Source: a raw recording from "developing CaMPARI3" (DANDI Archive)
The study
CaMPARI is a fluorescent calcium sensor that violet light converts permanently from green to red while calcium is high. It also dims reversibly when it binds calcium. To develop CaMPARI3, the authors expressed CaMPARI1 and candidate variants in mice with viral vectors and compared them by two-photon imaging.

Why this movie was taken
It is one of many recordings comparing variants, not chosen for what it shows. Living mouse phpV11-5 (P60) expresses CaMPARI1 variant 11 after retro-orbital injection of a PHP.N-capsid virus. Visual cortex, 140 µm deep, 950 nm, during visual stimulation of unstored type and timing. Left: fluorescence; active neurons should get darker. Right: same area, dimming below each pixel's 85th percentile in this clip, in noise units (1 black, 11 white). The 59.6 s clip has 150 frames, each averaging 12 raw frames (30 Hz; 0.4 s per frame), from raw frames 3514-5313 of 9640. It is a 172x172 px crop of a 512x512 field, enlarged 2-fold and smoothed; crop and excerpt were placed to include the clearest local dip in the authors' traces. Faint mottle is noise; motion, bleaching, stray light or vessel shadows can also show and were not corrected. Contrast is fixed; scale not recorded; the picture may be rotated or mirrored.

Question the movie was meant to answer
Does sensor fluorescence change during the recording, where and when, and are any changes local to cells or spread across the field?

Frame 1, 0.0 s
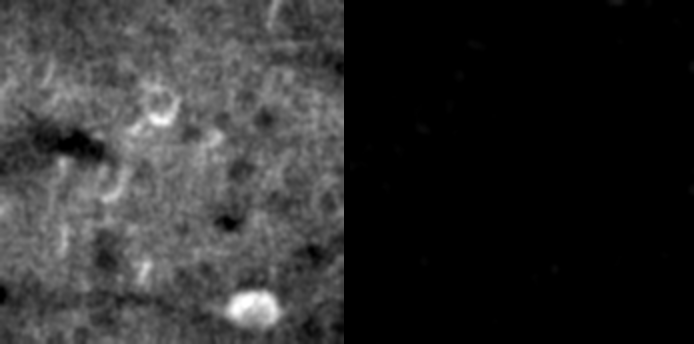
This is upper cortex, probably layer 2/3, in a living mouse, where neurons that took up the virus make CaMPARI1 variant 11. The sensor joins a photoconvertible fluorescent protein to calmodulin and a calmodulin-binding peptide. When a neuron fires, voltage-gated channels admit calcium, calmodulin grips the peptide and fluorescence falls; pumps and exchangers then clear the calcium and brightness returns. The recording probes this reversible dimming during visual stimulation, so an active cell should darken.

One neuron carries the sensor as a ring around a dark centre, as expected when it stays in the cytoplasm and out of the nucleus; a fainter arc nearby is probably another soma. A third cell is much brighter and filled throughout, perhaps from heavy expression with sensor in its nucleus, or because the focal plane cuts its cytoplasm. Short bright strands are probably dendrites, and the diffuse glow between somata is neuropil. The large elongated dark gap is probably a blood vessel, while smaller dark spots could be vessels in cross-section or unlabelled cells.

The dimming map is almost empty, so neither somata nor neuropil show a clear calcium rise relative to their own brighter level in this clip. Bleaching could also favour bright early frames, and a steady calcium level would be invisible here.

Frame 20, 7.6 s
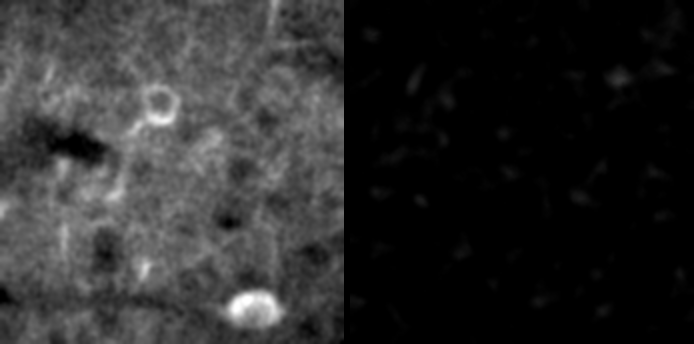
The tissue passes through a brief, shared drop in brightness that could be calcium entering many axons and dendrites together, but nothing marks it as calcium. Dimming is nearly absent until 2.4 s, appears in scattered patches from 3.2 s, spreads across most of the field by 5.2 to 6.4 s, and has largely gone by 7.6 s. At its deepest, near 6.0 s, the field is 4 to 5% below its starting level. A stimulus or a change in brain state could load the neuropil like this, with pumps and exchangers then clearing the calcium; because stimulus timing is unknown, neither cause can be preferred.

The loss is nearly even across the field, and the ring-shaped neuron loses about the same fraction as the neuropil, so neither it nor the bright filled cell shows a somatic response of its own. Such even scaling is also what blood absorbing light would give: in mouse cortex, cells filled with calcium-insensitive GFP dim and brighten under two-photon imaging as blood volume changes, and drifting gratings dim them [PMC12119086]. Slight tissue movement may add to it, since the ring looks more complete and the fainter arc changes outline. The recovery argues against bleaching as the cause.

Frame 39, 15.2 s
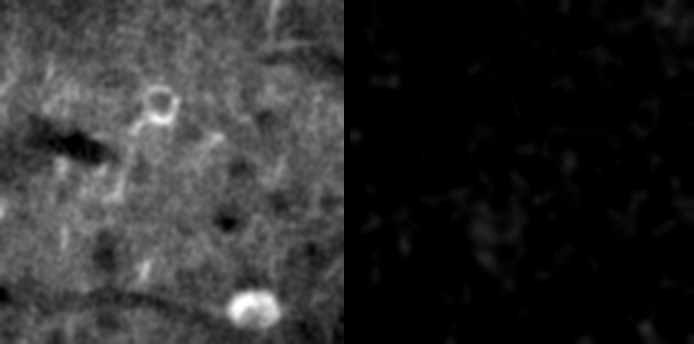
The neuropil's shared calcium signal, if it was one, is over. Dimming is almost absent from 8.8 to 10.0 s, then returns only as weak, scattered patches from 11.2 to 14.0 s that mostly change place between samples, as noise or small uncoordinated fluctuations would.

One faint patch in the neuropil below the ring-shaped neuron lasts from 14.0 to 15.2 s and looks roughly U-shaped at the end. It could be a local calcium rise in a cluster of processes, or in the cytoplasm of a soma too dim to make out, but it is too weak to call a response. The ring-shaped neuron and the bright filled cell stay near their own bright level, so neither shows clear firing-related calcium entry.

The tissue is probably shifting slowly through the focal plane: the curved dark band beside the filled cell, likely a vessel, sharpens while the fainter arc fades. That strengthens movement as an alternative for weak local dimming.

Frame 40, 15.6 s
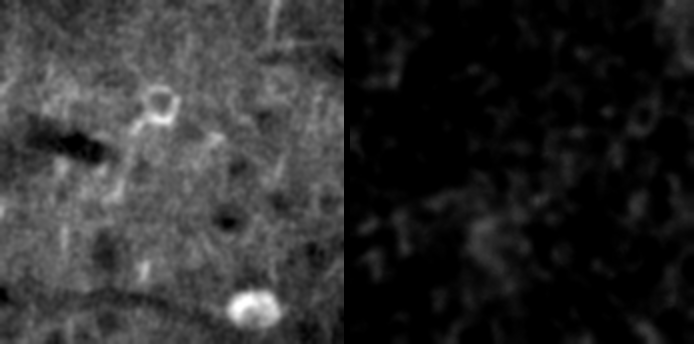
The neuropil below the ring-shaped neuron probably holds a small, local calcium rise, because its dimming has now persisted from 14.0 s and strengthens slightly here, whereas noise should change place between samples. The patch is now an uneven arc, stronger along one side. That still fits either a cluster of active processes or the cytoplasm of a dim soma around an unlabelled nucleus, but no cell outline is visible there to decide.

Weak dimming also appears in more of the surrounding neuropil within this 0.4 s, leaving much of the area around the elongated vessel quiet. This could be the start of another shared calcium rise or just a small field-wide drop in brightness; one sample cannot tell. The ring-shaped neuron and the filled cell remain at their bright level, so neither shows a clear calcium response. Their outlines barely move, which makes a sideways shift less likely, though a slight change of focus remains possible.

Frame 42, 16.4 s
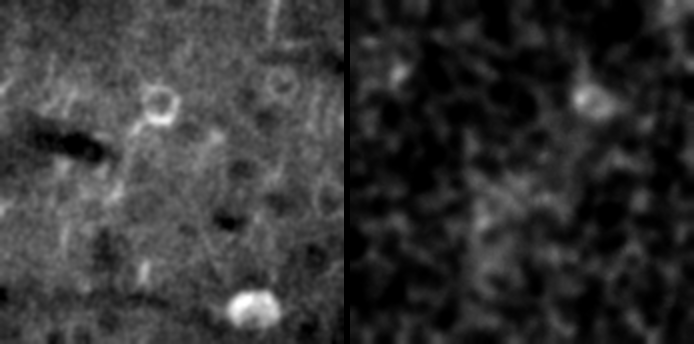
A neuron to one side of the ring-shaped cell has probably fired, giving the first local, cell-sized calcium signal of the clip. Dimming is absent there at 16.0 s and appears within one 0.4 s sample at 16.4 s. It fills a round patch about as wide as the ring-shaped neuron, with a weaker middle and a thin extension to one side. That fits calcium entering the cytoplasm around a nucleus, perhaps with the base of a dendrite. The cell was hidden because it was about as bright as the neuropil, and it now shows as a slightly darker spot.

Weak dimming also spreads through the neuropil from 15.6 s, and the earlier arc merges into a broader patch, so shared activity or a field-wide dip may accompany the cell's response. The ring-shaped neuron still does not dim. Another faint ring sharpens while the curved vessel blurs, so a focus shift could contribute; the next samples should show whether the cell's dimming persists.

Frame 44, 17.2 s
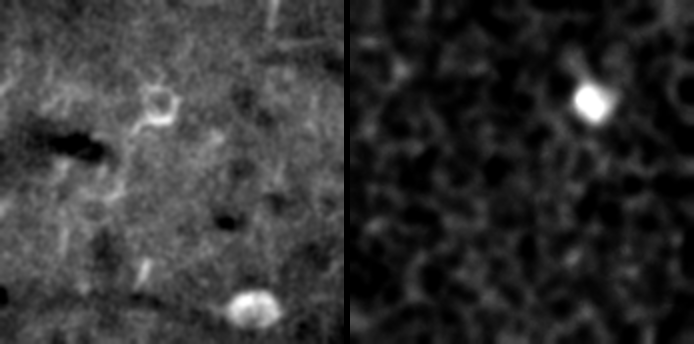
The neuron beside the ring-shaped cell is now strongly active. Its dimming climbs from moderate at 16.4 s to the top of the map's range by 16.8 s and stays there at 17.2 s, while its soma becomes a distinct dark spot, about 16% below its level before the response. A burst of spikes probably brings calcium in faster than pumps and exchangers remove it, so more sensor becomes calcium-bound and dim. Although the map saturates, the soma itself is only slightly darker at 17.2 than at 16.8 s, so the signal is near its peak. The weaker middle has filled in, perhaps from cytoplasm above and below the nucleus, or from the saturation and smoothing. A faint streak still leads away from the soma, probably a dendrite sharing the signal.

The surrounding tissue dims at the same time, but far less. Its shared dip deepens to 3 to 4% at 16.8 s and only starts to ease at 17.2 s. It could be neuropil calcium rising with the same input, or blood absorbing light across the field. The ring-shaped neuron falls by only about 2%, no more than its surroundings, so it stays quiet. The nearby faint ring fades and the filled cell shows a darker centre, but a shift in focus poorly explains such strong, confined dimming.

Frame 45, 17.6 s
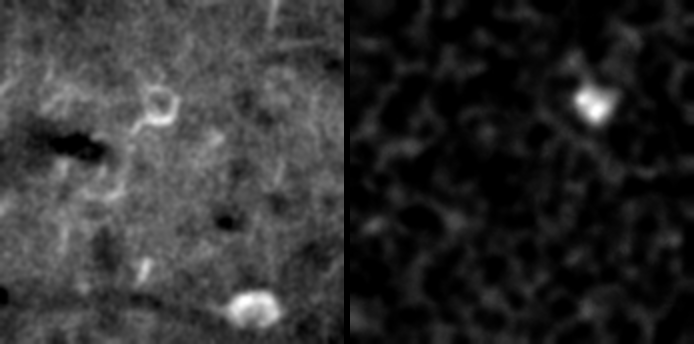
The active neuron's calcium has probably begun to fall. Its dimming, uniformly at the top of the map at 17.2 s, now reaches that level only in two small lobes, with the rest of the soma weaker. Spiking has probably slowed or stopped, so pumps, exchangers and calcium buffers outpace entry and the sensor starts releasing calcium. The sensor's own unbinding may lag behind, so the brightness need not track calcium exactly. Recovery is only partial: the soma is still a darker spot in the neuropil, and one sample cannot exclude a pause between bursts.

The uneven lobes favour saturation as part of why the middle looked filled earlier. They may be cytoplasm around the nucleus, but noise could also shape them. The probable dendrite still shows only faint dimming.

The surrounding neuropil becomes quieter still and the ring-shaped neuron stays near its bright level, so the strong response remains confined to this one cell.

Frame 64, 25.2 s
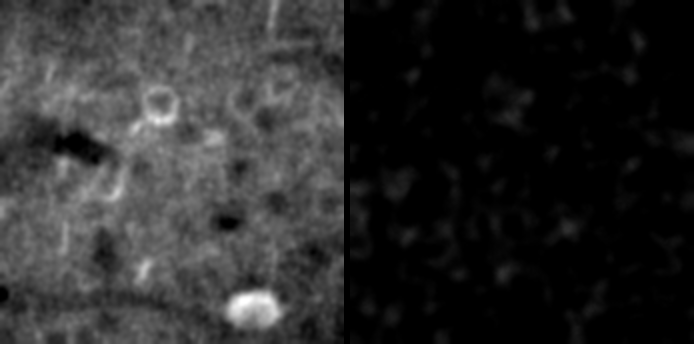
The active neuron has cleared its calcium and returned to rest. Its dimming, still strong at 17.6 s, is only a weak curved patch by 18.8 s and indistinguishable from background by 20.0 s, with no clear second response in the samples that follow. Spiking has probably stopped, letting pumps and exchangers lower calcium and the sensor regain brightness. This return argues against bleaching or permanent photoconversion, and it makes a pause between bursts less likely at 17.6 s.

By 24.0 to 25.2 s the same cell shows a faint bright rim around a darker centre. That supports a soma with sensor in its cytoplasm, although a slight focus shift may help reveal it.

The neuropil is very quiet at 22.8 and 24.0 s, so no shared calcium rise follows. At 25.2 s the ring-shaped neuron dims weakly for the first time, while its rim looks paler. It could be the start of a small calcium rise, but noise or a focus shift could explain one faint sample.

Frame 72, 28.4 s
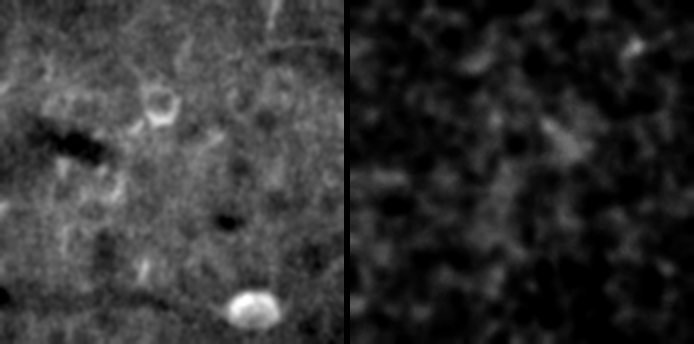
The ring-shaped neuron has probably fired, making the faint dimming at 25.2 s the start of a real calcium rise. Its whole soma dims clearly by 25.6 s, is darkest at 26.0 s at about 8% below its surroundings, then recovers through 26.8 and 27.2 s until it blends into the background by 28.4 s. This fast onset and slower recovery fit a short burst of spikes, followed by calcium clearance and release from the sensor; half the signal is lost in about 1.2 s, much as in the first neuron. CaMPARI1 is known to release calcium slowly [PMC6202339], so the sensor may set part of this pace. The response is weaker than the earlier neuron's and comes about 9 s later, so the two cells are active at different times.

The surrounding tissue dips too, by about 2%, at 25.6 to 26.0 s and recovers by 26.8 s. At 28.0 to 28.4 s a second shared dip begins, strongest around a short bright strand, probably a dendrite, beside this neuron. Local calcium could explain that spot, but the strand also fades and changes shape, as it would when leaving focus. The filled cell shows no clear response.

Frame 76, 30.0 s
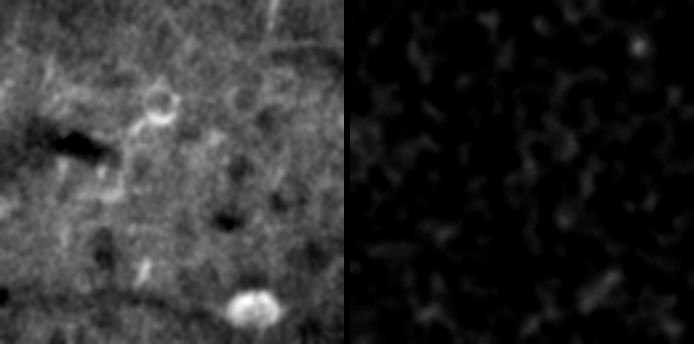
The weak shared dip ends here, and a small local calcium signal may rise and clear with it at the short bright strand beside the ring-shaped neuron. The broad dimming is deepest at 28.8 s, thins at 29.2 s and is nearly gone by 30.0 s, a brief course like the earlier shared episodes. Common input or brain state could load many processes together, but blood volume or movement could also dim them; recovery argues against bleaching.

The patch at the strand sharpens at 28.8 s into a U about as wide as a soma, holds at 29.2 s, and fades at 29.6 s. The quieter middle would suit cytoplasm around the nucleus of a dim neuron, and branching processes would also fit. However, the patch is only about 4% darker than its surroundings, half the ring-shaped neuron's response, and patches as strong appear elsewhere by chance, so it does not establish that a neuron fired.

The ring-shaped neuron stays recovered. Faint dimming along the filled cell's edge at 30.0 s more likely reflects slight movement than firing.

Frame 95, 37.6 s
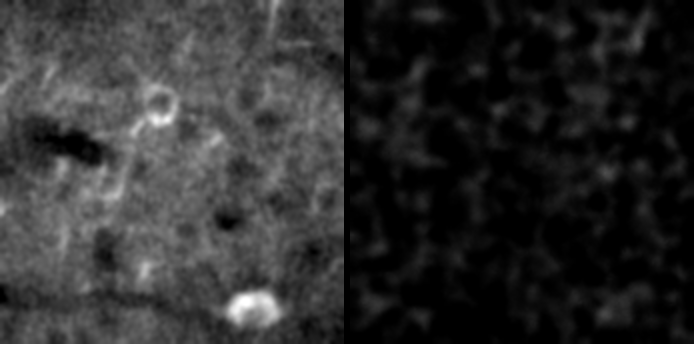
The neuron that fired strongly near 17 s probably responds again, more weakly. Its soma darkens from 34.4 s, reaches about 5% below its surroundings at 35.2 s, against about 14% the first time, eases slightly, dims again at 36.8 s and is still recovering at 37.6 s. The return of an oval dark spot at the same place, lasting about 3 s, fits a few spikes renewing calcium entry before pumps and exchangers can clear it, although the signal is only a little above local noise. The ring-shaped neuron and the filled cell show no such response.

The surrounding tissue goes through weak, shared fluctuations. It is nearly silent at 31.2 s, dims faintly at 32.0 to 32.4 s, is quiet again at 33.6 s, then dims broadly from 34.4 s, deepest at 36.8 s, and only partly recovers by 37.6 s. Loosely synchronised input to many axons and dendrites could do this, but so could blood volume.

A patch that returns beside the short bright strand at 32.4 s is too weak and brief to call a response. A small spot near the upper vessel-like band keeps showing as dim because it lost its early brightness between about 16 and 20 s and never regained it, as when a fine process drifts out of focus.

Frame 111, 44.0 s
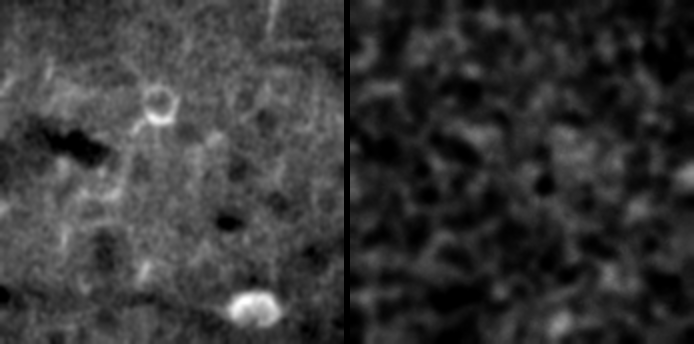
The tissue goes from near rest into a slow, shared dip, with no neuron giving a clear somatic calcium response. The leftover dimming clears by 38.8 to 39.2 s, begins to return at 39.6 s and covers most of the field by 40.0 s. It deepens a little to 42.4 s, eases at 43.2 s and becomes clearly stronger at 44.0 s. Loosely synchronised calcium entry into many axons and dendrites could build this way. Blood volume, bleaching or a drifting focus could also do so; a return to brightness would argue against bleaching.

The ring-shaped neuron and the filled cell show no response beyond that of their surroundings. The strongest local spots, including one near the filled cell at 42.0 s, mostly change place between samples. At 44.0 s a broader patch lies beside the short bright strand, which has faded, and another near a faint ring, now less distinct. Another rounded outline appears by the fainter arc at 38.8 s and then weakens, so small focus shifts may contribute.

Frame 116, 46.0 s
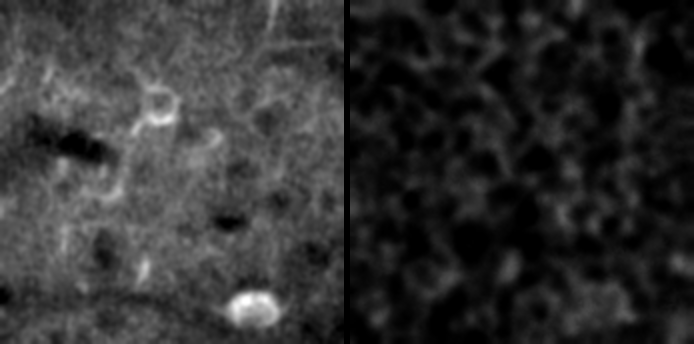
The slow shared dip peaks and partly recovers. Dimming is broadest at 44.4 s, weakens through 44.8 and 45.2 s and is about half as strong by 46.0 s, which brings the field back to its level near 42 s but not to the brightness it had at 39 s. Calcium clearing from many axons and dendrites could produce this return, and blood leaving the field could as well. The incomplete recovery leaves room for slow bleaching or drift beneath the brief dip.

The short bright strand beside the ring-shaped neuron sharpens into a hook as brightness recovers, so a small focus shift may contribute there. The patch beside the strand fades on the same schedule as the field, and is therefore weak evidence for a separate local response.

The ring-shaped neuron still shows no clear calcium rise. The filled cell dims weakly across its body at 46.0 s, by only about 1% more than the field, and its centre and rim lose similar fractions. That is too little to call calcium entry, and slight movement would do the same.

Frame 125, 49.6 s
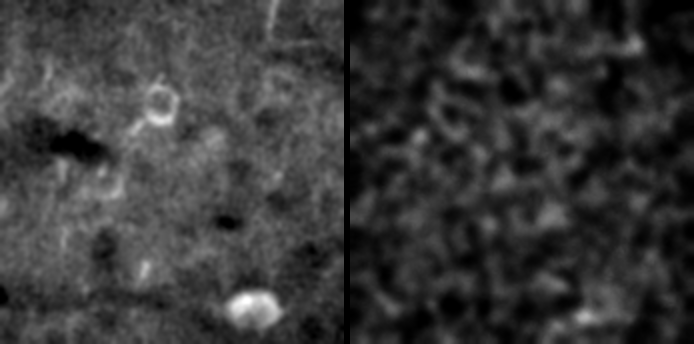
The shared dip eases further, then another weak one starts. Dimming is lowest at 46.4 to 47.2 s but does not vanish as it did near 39 s, reappears more widely at 47.6 to 48.0 s, and spreads across most of the field by 49.6 s. Loosely synchronised calcium entry into many axons and dendrites could cause this, as could blood volume. The hooked strand and the process at the ring-shaped neuron's soma become shorter or less distinct, and the fainter arc blurs into a diffuse patch, so slight focus shifts may add to it. However, bright and dark parts of the tissue lose light together and the field stays in register, which movement alone explains less well.

The filled cell's weak dimming fades by about 48.0 s as its centre brightens, then returns mainly along one lower edge at 49.6 s. This patchy course supports movement over a calcium response.

The ring-shaped neuron keeps its bright rim and shows no clear response. A faint ring of dimming beside it at 48.0 s breaks up by 48.8 s, and a curved outline nearer the elongated vessel at 49.6 s is a single sample, so neither establishes that a neuron fired.

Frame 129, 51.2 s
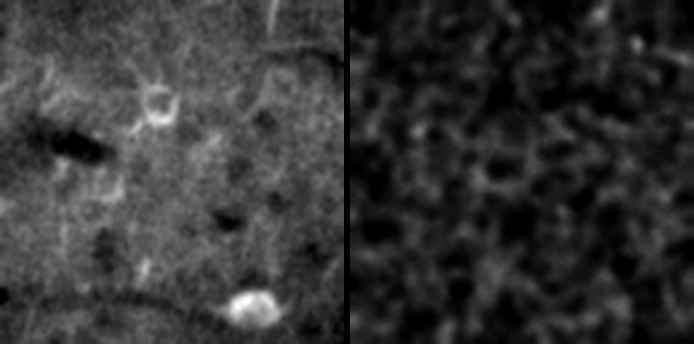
The weak shared dip peaks and begins to clear, while a dim neuron below the ring-shaped cell may have a small calcium rise of its own. Broad dimming is strongest around 50.0 to 50.4 s, weakens at 50.8 s and is a little over half as strong at 51.2 s. Many processes clearing calcium together could do this, and so could a passing change in blood volume.

The local signal starts as a small patch at 49.6 s, becomes a U about as wide as a soma by 50.4 s, then fades to a faint ring around a quiet centre at 51.2 s. That shape suggests cytoplasm around a nucleus. However, it lies more than a soma's width closer to the ring-shaped neuron than the weak arc seen near 15 s, so it is not that signal returning. It is only about 3% darker than its surroundings and no cell outline confirms it.

The vessel-like bands sharpen as the dip clears, and fresh dimming along the upper band at 50.8 to 51.2 s fits movement better than calcium. The filled cell's edge dimming also fades, and the ring-shaped neuron shows no clear response.

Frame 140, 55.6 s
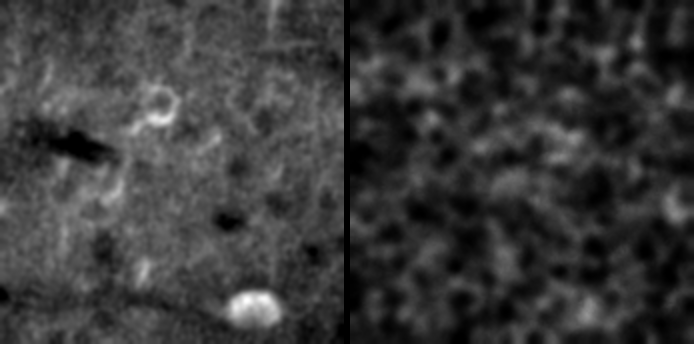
The shared dip eases for about two seconds, then another weak one begins. From 52.0 to 54.0 s dimming is reduced but still present over much of the field, about as strong as at the height of the dip near 29 s, so the tissue does not return to its early brightness. It then strengthens from 54.4 s to 55.6 s. Many axons and dendrites admitting calcium together could cause the rise, and blood volume could too, while the raised floor probably reflects slow bleaching or drift. The ring-shaped neuron's rim looks more open and the elongated vessel's outline changes, so a small focus shift may contribute.

The possible dim neuron below the ring-shaped cell loses its faint ring by 52.0 s. At 55.6 s that area holds only a diffuse patch, which does not strengthen the case for a soma. Dimming beside the short bright strand returns, again during a shared dip. Farther out, beyond the small dark vessel-like spot, a C-shaped patch appears at 55.6 s around a faint dark centre; it could be a dim soma, but needs to persist.

The filled cell dims weakly across its body at 54.8 s, then only in part, so calcium entry is unproven. The ring-shaped neuron shows no clear response.

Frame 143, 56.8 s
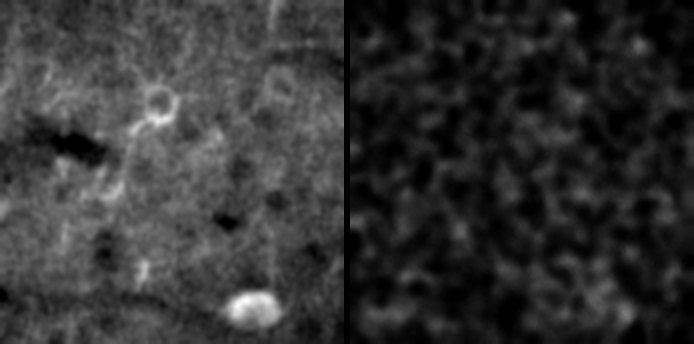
The weak shared dip partly clears, as many axons and dendrites would if they lowered calcium together, or as the tissue would if blood volume changed back. Dimming stays broad at 56.0 s, eases by 56.4 s and is about a third weaker at 56.8 s, still well above the quiet periods of the first half. The faint ring sharpens and the process leaving the ring-shaped neuron can be followed farther toward the vessel, so a small return toward an earlier focal plane may contribute.

The C-shaped patch becomes diffuse and weakens through 56.0 and 56.4 s, so it does not establish a firing neuron. Dimming beside the short bright strand fades with the shared dip, offering little evidence of separate activity, although the strand itself blurs as brightness returns, which a simple refocusing would not explain.

The ring-shaped neuron shows no clear somatic response. The filled cell keeps only weak dimming, mainly along one edge as its outline tilts, which fits movement better than calcium entry.

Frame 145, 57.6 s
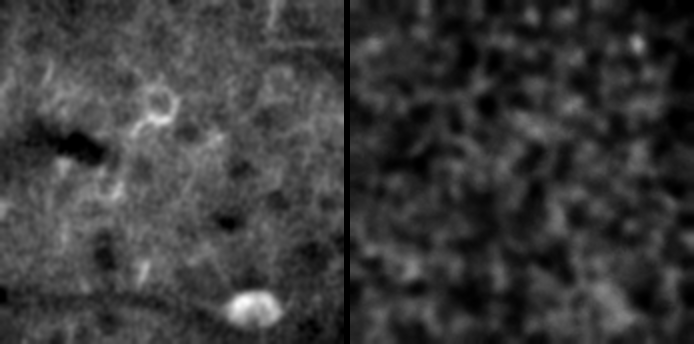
Another weak, shared dip begins before the last one has fully cleared. Dimming is reduced but still widespread at 56.8 s, grows at 57.2 s and spreads over much of the field by 57.6 s, far below the strong somatic response seen earlier. Loosely synchronised calcium entry into many axons and dendrites could start this way, and a change in blood volume explains it at least as well. The process leaving the ring-shaped neuron can no longer be followed as far, the faint ring blurs and the strand near the elongated vessel loses its hook, so a slight focus shift may also contribute.

A patch just beside the ring-shaped neuron lasts through all three samples and strengthens slightly, where the tissue also looks darker. It could be a small local calcium rise, but has no clear soma shape. The ring-shaped neuron itself looks slightly paler at 57.6 s without a matching somatic response.

The filled cell's weak dimming moves from its edge onto more of its body, a shift that still fits movement better than calcium entry.

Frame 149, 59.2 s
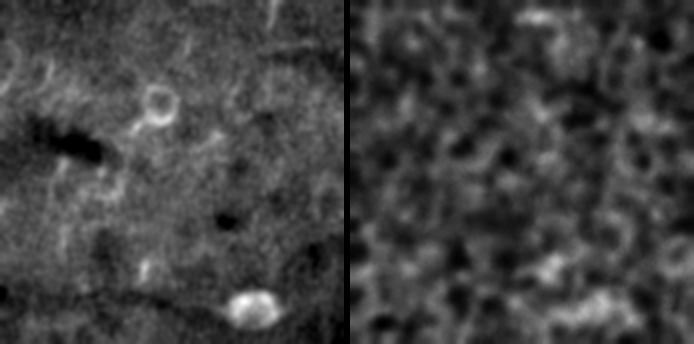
The shared dip deepens as the clip nears its end, taking the field to its lowest brightness so far. Dimming eases slightly around 58.4 s, then spreads and strengthens by 59.2 s, as if many axons and dendrites held or regained calcium together; blood volume or slow bleaching could add to it. The faint ring disappears, a curved process appears at the edge of the field, and the upper vessel-like band tilts, so some tissue movement is likely too.

A patch in the neuropil above the filled cell is the clearest local change. It appears around 58.8 s and by 59.2 s is about 5% darker than its surroundings, as strong as other weak local signals in the clip. It could be calcium rising in a cluster of processes or a dim soma, but it has no cell outline and no recovery is seen to test it. A soma-sized ring of dimming farther out also persists from 58.8 s.

The filled cell dims more persistently than before and forms a band across its body at 59.2 s. However, both its centre and its rim lose about 3 to 4% from 56.8 s, only slightly more than the field, and the dimming runs past the cell's edge, so calcium entry is not shown. The patch beside the ring-shaped neuron breaks up, and that neuron shows no clear response.

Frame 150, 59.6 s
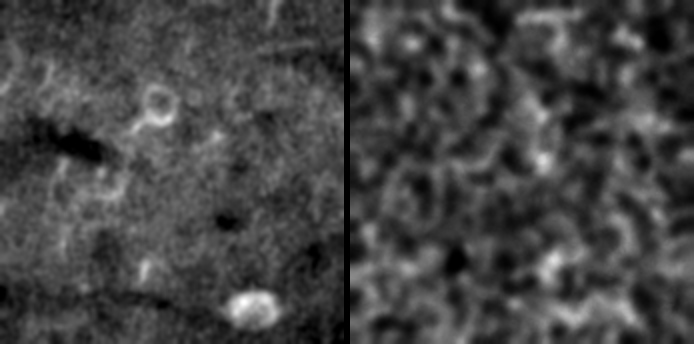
The shared dip is still deepening as the clip ends, at the lowest field brightness of the whole recording, so its recovery cannot be followed and slow bleaching or drift cannot be excluded for this last episode. Dimming is patchy across the field and slightly stronger than at 59.2 s, as if calcium in many axons and dendrites stayed raised, or as if less light reached or left the tissue.

The patch in the neuropil above the filled cell persists and reaches about 6% below its surroundings, so a local calcium rise there remains possible, though it has no clear soma shape. The filled cell's band becomes an irregular strip, a spot beside the ring-shaped neuron strengthens and the soma-sized ring opens into an arc, but this last sample is averaged over less time and is noisier, so these changes of shape say little. The ring-shaped neuron stays quiet.

Over the whole clip, two neurons gave convincing somatic responses, one strong near 17 s and one weaker near 26 s. The first probably responded again, more weakly, near 35 to 37 s, and all three signals recovered. The repeated field-wide dips remain ambiguous between shared calcium activity and blood volume, light changes or movement.

